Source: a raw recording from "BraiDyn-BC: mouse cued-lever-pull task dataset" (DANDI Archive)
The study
A shared collection of wide-field cortical imaging with behavioural measurements. Over 15 sessions, 25 water-restricted, head-fixed mice were trained to pull a lever with the right forelimb within 1 s of a tone and hold it for water.

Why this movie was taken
One recording of many, collected to relate cortex-wide activity to movement and learning; not chosen for its content. Male VGluT1-Cre::Ai162 mouse VG1-GC#48, awake, training day 14. GCaMP6s in excitatory neurons reports population calcium, imaged through intact skull. Olfactory bulbs top, visual cortex bottom, left hemisphere left. Left panel: blue-excited fluorescence, fixed contrast. Right panel: blue minus violet dF/F against each pixel's 25th percentile in the clip, -3.7% (black) to +29.2% (white); some blood-flow signal remains on vessels. 0-59.4 s, 199 frames, about 0.3 s apart, each averaging 9 raw frames, so faster changes are blurred. Scale not recorded. Tones (0.2 s): 8.0, 14.4, 51.7, 57.9 s (successful pull); 3.8, 28.0, 36.8 s (pull too short). Water: 8.5, 15.3, 52.1, 58.4 s. Pulls also between trials, e.g. 21.1-24.6, 32.7-33.4, 42.2-43.3 s. Licks accompany many pulls, e.g. 8.2-9.4, 15.0-16.2, 51.9-53.3 s.

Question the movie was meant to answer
Does cortical activity change around tones, pulls, licks and water, where and when, and does it differ between rewarded, unrewarded and uncued pulls?

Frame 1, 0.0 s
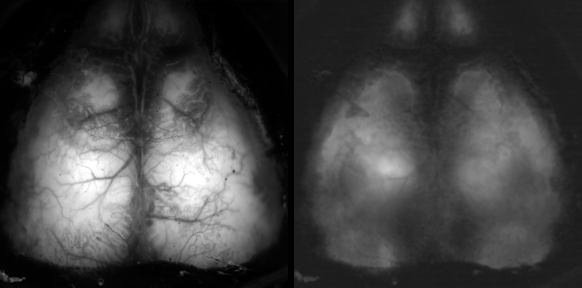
The dorsal cortex of an awake mouse is viewed through intact skull: two hemispheres, the olfactory bulbs in front, frontal motor areas behind them, then somatosensory and finally visual cortex. Excitatory neurons carry GCaMP6s, so when a population fires, calcium enters and fluorescence rises within a fraction of a second, then decays more slowly. Each pixel pools many cell bodies and much neuropil. Motor and somatosensory cortex normally exchange commands and limb feedback, largely for the opposite side of the body, so a right-forelimb pull should engage the left hemisphere strongly, while licking should recruit both sides. The experiment asks how tone, pull, lick and water shape this activity in a trained animal.

The cortex is already widely active, though the first listed tone is 3.8 s away. A medial patch of the left hemisphere, probably limb or trunk sensorimotor cortex, is highest at about 18% above its baseline, against 13% on the right. Lateral, probably orofacial, cortex is raised by 12-13% on both sides, frontal and visual cortex and the olfactory bulbs by about 6-7%, and medial posterior cortex least. This pattern fits body movement, with a left excess from the right limb or its feedback, perhaps lingering from before the clip, but a spontaneous event is possible. The dark line through the patch is a surface vessel, where blood absorption distorts the calcium reading.

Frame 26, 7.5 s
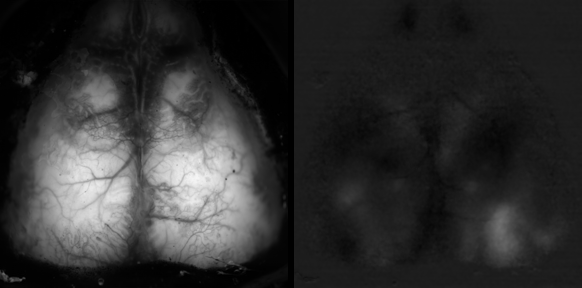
The first cued attempt recruits sensorimotor cortex on both sides, although the pull is too short and earns no water. The cortex is near baseline until the pull and first lick at 4.0-4.2 s, when frontal, limb and lateral areas rise together. By 5.1 s limb cortex reaches about 22% on the left and 20% on the right. Commands, limb feedback, licking and general body movement probably add up here. The lopsided pattern at 4.8 s, one hemisphere high and the other low for a single frame, appears while raw fluorescence drops, so it is a disturbance rather than a firing change. The early midline signal at 4.2-4.5 s follows surface vessels and may be brain motion or blood volume. Like the opening pattern, this response fades within about 1.2 s, as firing falls and calcium is cleared, while the bulbs outlast it, perhaps through sniffing. Residual blood-flow signal may deepen the dips.

Between these events, with the body nearly still, visual cortex fires strongly on both sides: it climbs from 2.4 s to about 23% at 2.7 s, with retrosplenial cortex at 14% and limb cortex near baseline. This burst is as large as the movement response, yet no listed event is near. It is probably spontaneous or arousal-related. At 7.5 s a weaker patch appears in right visual cortex, before the 8.0 s tone and so not a response to it.

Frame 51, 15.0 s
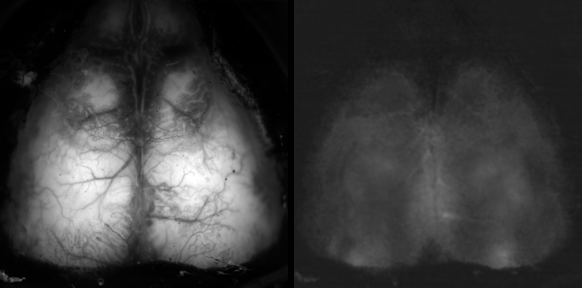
The first successful trial recruits almost the whole dorsal cortex, then narrows to sensorimotor areas. At 8.4 s, as the pull and licking begin, frontal, limb, lateral and visual areas are already raised on both sides. Limb cortex keeps climbing to about 16% at 9.6-10.2 s, around lever release, when the right side is equal to or slightly above the left. The near symmetry suggests that licking, posture and arousal add to the right-limb command. The midline signal at 8.4-9.3 s follows surface vessels, so blood volume or brain motion explains it better than retrosplenial firing. Cortex is at or below baseline by 11.4-11.7 s, but the olfactory bulbs, which peak later at 9.9-10.8 s, fall more slowly, perhaps from sniffing.

Between trials a left visual patch appears at 12.0-12.6 s and grows into a bilateral visual burst of about 14% at 12.9-13.2 s, with weaker retrosplenial and frontal activity. It ends by 14.1 s, before the tone, with no listed event, so it is again probably spontaneous or arousal-related.

The cortex stays near baseline at 14.4-14.7 s, as the second tone sounds, then rises diffusely at 15.0 s as the pull (14.9 s) and licking begin. Water comes only at 15.3 s, so this onset does not need reward, and its timing fits movement better than tone. Bright midline vessels appear again.

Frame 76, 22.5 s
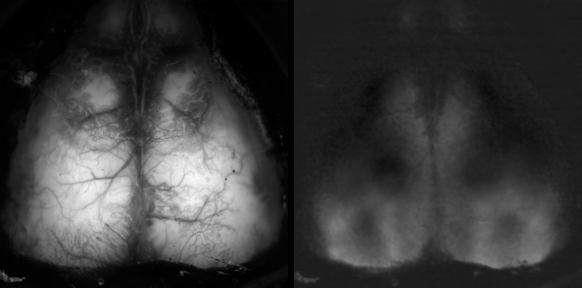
The second rewarded trial turns the diffuse start into strong bilateral sensorimotor activity. Medial limb/trunk cortex peaks at 15.9 s, about 22% on the left and 17% on the right, with frontal, lateral and later olfactory bulb signals raised. Pull commands and feedback, licking and reward-related arousal probably add together, while the midline at 15.3-15.9 s again follows vessels. Limb cortex is back near baseline by 17.4 s although the lever is held until 18.5 s, so holding does not need sustained strong limb-area activity. A second, symmetric limb rise to about 10% at 18.6-18.9 s comes with lever release and has no new reward. The bulbs and right visual cortex stay up between the two.

At 20.1 s medial frontal and retrosplenial cortex rise weakly while sensorimotor cortex is low. The uncued pull from 21.1 s brings only weak frontal, lateral and limb activity, slightly more on the right, at 21.3-21.6 s. Then, in mid-hold, visual cortex bursts to about 18% on both sides at 22.2 s, with retrosplenial cortex at 10% and little limb activity, and has more than halved by 22.5 s. This suits an internally generated or arousal-linked event better than a pull command. Limb cortex is again low during the hold; residual blood-flow signal may deepen that dip.

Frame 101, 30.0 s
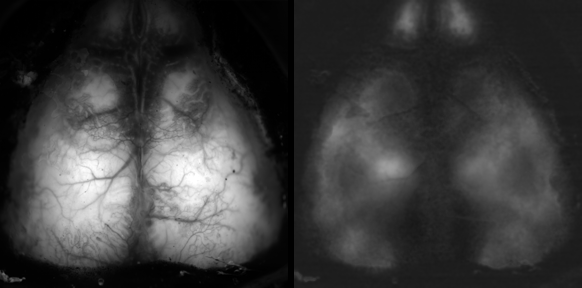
The cortex builds a strong bilateral sensorimotor response twice, once late in an uncued pull and once in a failed trial, so neither tone nor water is required. At 23.7 s, with the lever still held, frontal and midline areas rise first. Limb and lateral cortex follow at 24.0-24.3 s, around a lick, and peak at 24.6 s as the lever is released, about 22% on the left and 16% on the right. Preparing release, posture change, mouth movement and limb feedback could all contribute. The left medial focus is the last cortical part to fade, while the olfactory bulbs peak later.

With the body almost still, visual cortex then produces a very strong bilateral burst: from little activity at 26.4 s to about 28% at 26.7 s, with retrosplenial cortex at 10% and limb cortex at 3%. It is gone by 27.6 s. No tone, pull or lick is near, so it is probably spontaneous.

After the 28.0 s tone, limb cortex stays at or below baseline for about 0.8 s, until the pull starts at 28.8 s. Activity then spreads over frontal, limb and lateral areas, with vessel-patterned midline signal during licking at 29.1 s, and limb cortex peaks at 29.7 s (17% left, 13% right). The response therefore follows movement rather than sound. The bulbs rise with both sensorimotor peaks, so their activity does not depend on reward; sniffing or arousal remains plausible.

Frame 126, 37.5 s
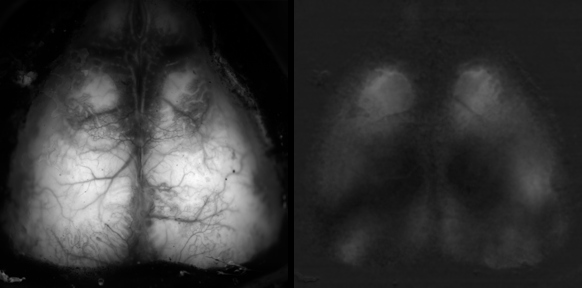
The cortex shifts from a visual burst to sensorimotor activity around an uncued pull, without tone or water. Right visual cortex starts at 31.8 s, and by 32.1 s both sides are strongly active (about 27% right, 19% left), with retrosplenial and right-biased medial frontal cortex raised and limb cortex near baseline. This is 0.6 s before the listed pull, so it could be arousal, preparation or a spontaneous event. Frontal, limb and lateral areas rise from 33.0 s, during the pull and licks, and peak at 33.3-33.6 s, with limb cortex at 16% left and 11% right, as expected for right-limb commands and feedback. The olfactory bulbs follow at 33.9 s. Limb cortex is back at baseline by 34.5 s.

Frontal cortex then rises alone on both sides at 35.1-35.7 s, with no listed event, and lateral visual patches follow at 36.0-36.3 s, 0.5 s before the tone. At 37.2-37.5 s, after this failed trial's tone but before or just as the pull begins (37.6 s), both frontal areas are raised by about 6%, with weaker lateral activity and limb cortex at baseline. Motor planning or orofacial preparation is plausible, but the similar uncued frontal rise at 35.7 s means the tone cannot be credited with certainty.

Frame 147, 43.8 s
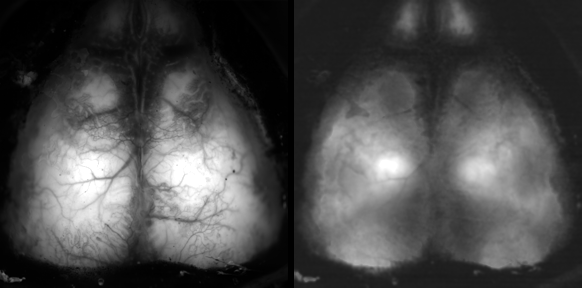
The failed trial ends with a short frontal and lateral response, whereas later uncued movements drive limb cortex far more, so response size follows neither tone nor reward. At 37.8 s, during the brief pull and without licks, frontal cortex reaches about 12% and lateral cortex 10% on both sides, but limb cortex only 5-6%. Everything is near baseline by 38.7 s. Frontal motor areas thus engage fully while limb feedback stays small, which suits a weak or aborted movement; the olfactory bulbs rise modestly.

Visual cortex then bursts, first mainly on the right (about 29% against 9% at 39.3 s), then equally at 39.6 s. By 40.5-40.8 s medial frontal, retrosplenial and visual cortex are raised around low limb areas. A short uncued pull at 41.0-41.2 s turns this into near-global activity at 41.1-41.4 s, with limb cortex at 12-14% and visual and posterior-lateral areas stronger still. Limb foci are already fading at 41.7 s.

The longer pull from 42.2 s recruits limb and lateral cortex again, and they keep growing to 26% left and 23% right at 43.8 s, 0.5 s after it ends. Raw fluorescence brightens there too, supporting a real calcium rise. Release, limb feedback and body movement probably add to the pull command. The vessel-patterned midline returns at 42.9-43.2 s, near a lick.

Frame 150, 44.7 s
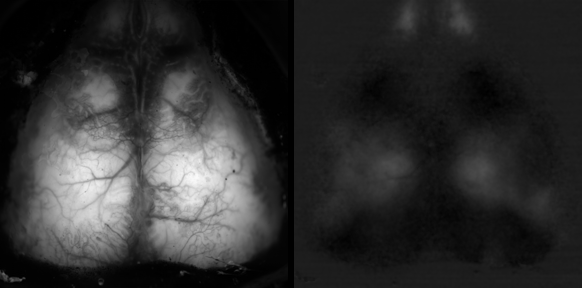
The cortex shuts down within 0.9 s of the post-pull peak, as firing drops and calcium is cleared from the excitatory neurons; raw fluorescence dims too. The fall is staggered. Frontal motor and medial posterior cortex reach or pass below baseline by 44.4 s, while visual cortex stays slightly raised before dipping by 44.7 s. Limb/trunk areas and a right posterior-lateral patch last longest. Limb areas started highest, so their persistence need not mean longer firing, but early frontal loss fits motor commands ending before body feedback.

The left limb focus fades faster than the right, so by 44.4 s the two sides are about equal at 10%. The left excess was therefore brief, as expected from right-limb movement, while the symmetric remainder probably reflects posture or whole-body movement.

The left limb signal halves in about 0.5 s. That is within the range of GCaMP6s in cortical neurons of other transgenic mice, 0.4-0.65 s on average (PMC4177405), so firing must have dropped abruptly at or soon after the peak. Dips below baseline may still include residual blood-flow signal. The olfactory bulbs again outlast most of the cortex before weakening, consistent with continued sniffing.

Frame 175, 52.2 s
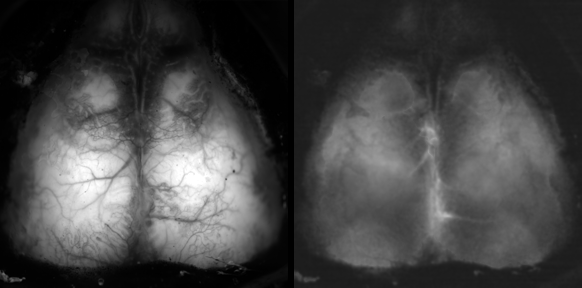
The cortex runs from a visual burst into sensorimotor activity around another short uncued pull, then responds broadly to the next rewarded trial. After dipping below baseline at 45.0 s, it shows rising visual and retrosplenial activity from 46.2 s. At 46.8 s right visual cortex reaches about 26% against 9% on the left, with limb cortex at baseline. Frontal and lateral areas join at 47.1 s, just before the pull (47.3-47.6 s) and a lick, and limb cortex peaks at 47.7 s, 15% left and 13% right. Tone and water are absent, so voluntary movement suffices; the frontal lead may be preparation. By 48.3-48.6 s only compact limb/trunk foci remain, brighter on the left, over low visual and frontal areas. The olfactory bulbs rise by only about 2%, so they do not simply mirror limb cortex.

Retrosplenial cortex rises at 49.8 s, flanking a dark midline, with a small left limb focus persisting. No event is listed there, so an arousal shift or spontaneous activity is plausible.

At 51.9-52.2 s, as the next cued pull and licks begin, frontal, lateral, limb and visual cortex rise on both sides. Licking began 0.2 s before water, so anticipation, pulling and orofacial movement probably dominate over reward. The brightest midline signal follows vessels, unlike the earlier retrosplenial bands, so blood volume or brain motion is its likelier source.

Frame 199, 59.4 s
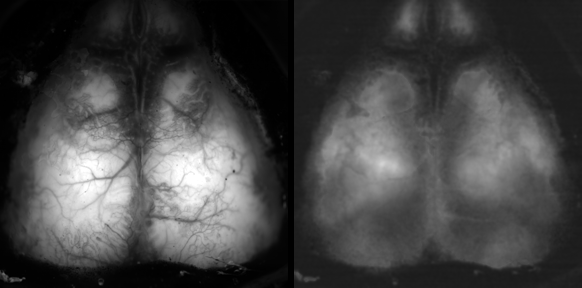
Two rewarded trials again drive bilateral sensorimotor activity. In the first, frontal (10-12%) and lateral (17-18%) cortex lead at 52.5-52.8 s, during licking, while limb cortex climbs on to a symmetric 19% at 53.7 s, as the lever is released. The olfactory bulbs peak at 54.0 s, and a right visual patch is active. By 54.6 s limb areas have weakened, leaving lateral frontal and probably orofacial cortex strongest while midline and visual areas are low. Swallowing or continued mouth movement is plausible. Most cortex is near baseline by 55.8 s.

A broad posterior burst follows at 56.4-56.7 s, with the body nearly still: right visual cortex reaches 18%, left 10%, and most other areas 2-9%. No event is listed, so it is probably spontaneous or arousal-related, and it is over by 57.3 s, before the 57.9 s tone.

At 58.2 s, as the pull starts and before water, the midline signal again follows vessels and lasts through the licks. Blood flow driven by local neurons usually rises more slowly, so brain motion or a quick blood-volume change with mouth and body movement is likelier. The left limb focus peaks at 58.8 s (20% against 14% on the right) and is still 18% at 59.4 s with the lever held, fitting right-limb use, while lateral and bulb signals probably add licking and sniffing. Similar peaks in uncued pulls argue against a reward-specific pattern.

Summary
The cortex of this awake mouse shows two recurring kinds of activity. In one, excitatory neurons of limb/trunk, lateral and usually frontal cortex fire on both sides around movement, on average with a small left excess that fits right-limb use. In the other, visual and retrosplenial cortex burst, often with medial frontal cortex, while limb cortex stays near baseline.

Sensorimotor peaks come at 0.0, 5.1, 9.6-10.2, 15.9, 18.9, 24.6, 29.7, 33.6, 37.8, 41.4, 43.8, 47.7, 53.7 and 58.8 s. All after the opening accompany a listed pull or its release. Limb activity follows measured body movement closely (correlation 0.90 in 2 s steps), so commands, limb feedback, licking and posture probably add together. Peaks fade within about 1-2 s, as firing falls and calcium is cleared.

Visual bursts come at 2.7, 12.9, 22.2, 26.7, 32.1, 39.3, 46.8 and 56.4 s and reach 14-28% averaged over both sides. The two kinds are not strictly exclusive: visual cortex also joins some movement responses (8.4, 41.4, 43.8 s). The vessel-patterned midline signal appears with nearly every lick bout, so motion or blood volume explains it better than retrosplenial firing.

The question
Partly answered. Cortical activity changes around these events mainly as a bilateral sensorimotor rise that starts with the pull or just before it and peaks within about 2 s of pull onset, or near release in long pulls (24.6, 53.7 s). Long holds at 16.8-18.5 and 21-23.4 s do not sustain it. After the 28.0 s tone limb cortex waits 0.8 s for the pull. In another session of this mouse, seven of ten tones with neither pull nor lick in the next second or so left limb cortex at 6% or less over about 1.2 s, while three missed tones followed by licks reached 18-20%. The tone alone therefore adds little there.

Limb peaks averaged over both sides are 16-20% in four rewarded trials, 13-24% in five uncued pulls, and 21, 15 and 6% in three failed trials. Frontal and lateral activity overlap too; the failed trial with the smallest limb response has one of the strongest frontal ones (12% at 37.8 s). No reward-specific pattern is visible, and the sample is small. Tone, pull, lick and water still overlap within about a second, so their separate contributions remain unresolved.

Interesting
1. Large visual-retrosplenial bursts rise within about 0.3-0.6 s, often when the body is still (2.7, 26.7, 39.3 s). Some precede a pull (32.1, 46.8 s), others do not. Similar bursts occur in this mouse at rest and in another session, so the task is not needed. Spontaneous events, arousal, eye movements or blinks are candidates. I am sure of the bursts, unsure of the cause. Test: record pupil and eyelids, and repeat in darkness.

2. The olfactory bulbs rise with most sensorimotor peaks, rewarded or not, usually peak 0-0.9 s later and outlast the cortex (11.4, 44.7 s), but barely respond at 47.7 s. The population activity of mitral and tufted cells is modulated by sniffing even without odour (PMC3610170), so movement-coupled sniffing could drive this. Confidence is moderate, because dim bulb tissue is sensitive to motion and background light. Test: record breathing, block the nostrils, and image a calcium-insensitive fluorophore.

3. Visual bursts can start mainly on one side: right at 31.8, 39.3 and 46.8 s, left at 12.6 s, with the other side often joining within 0.3 s. Eye movements, one-sided visual input or spread from a local event could explain this. Confidence in the asymmetry is good, in any cause low. Test: track both eyes, image faster, and map visual areas in the same mouse.

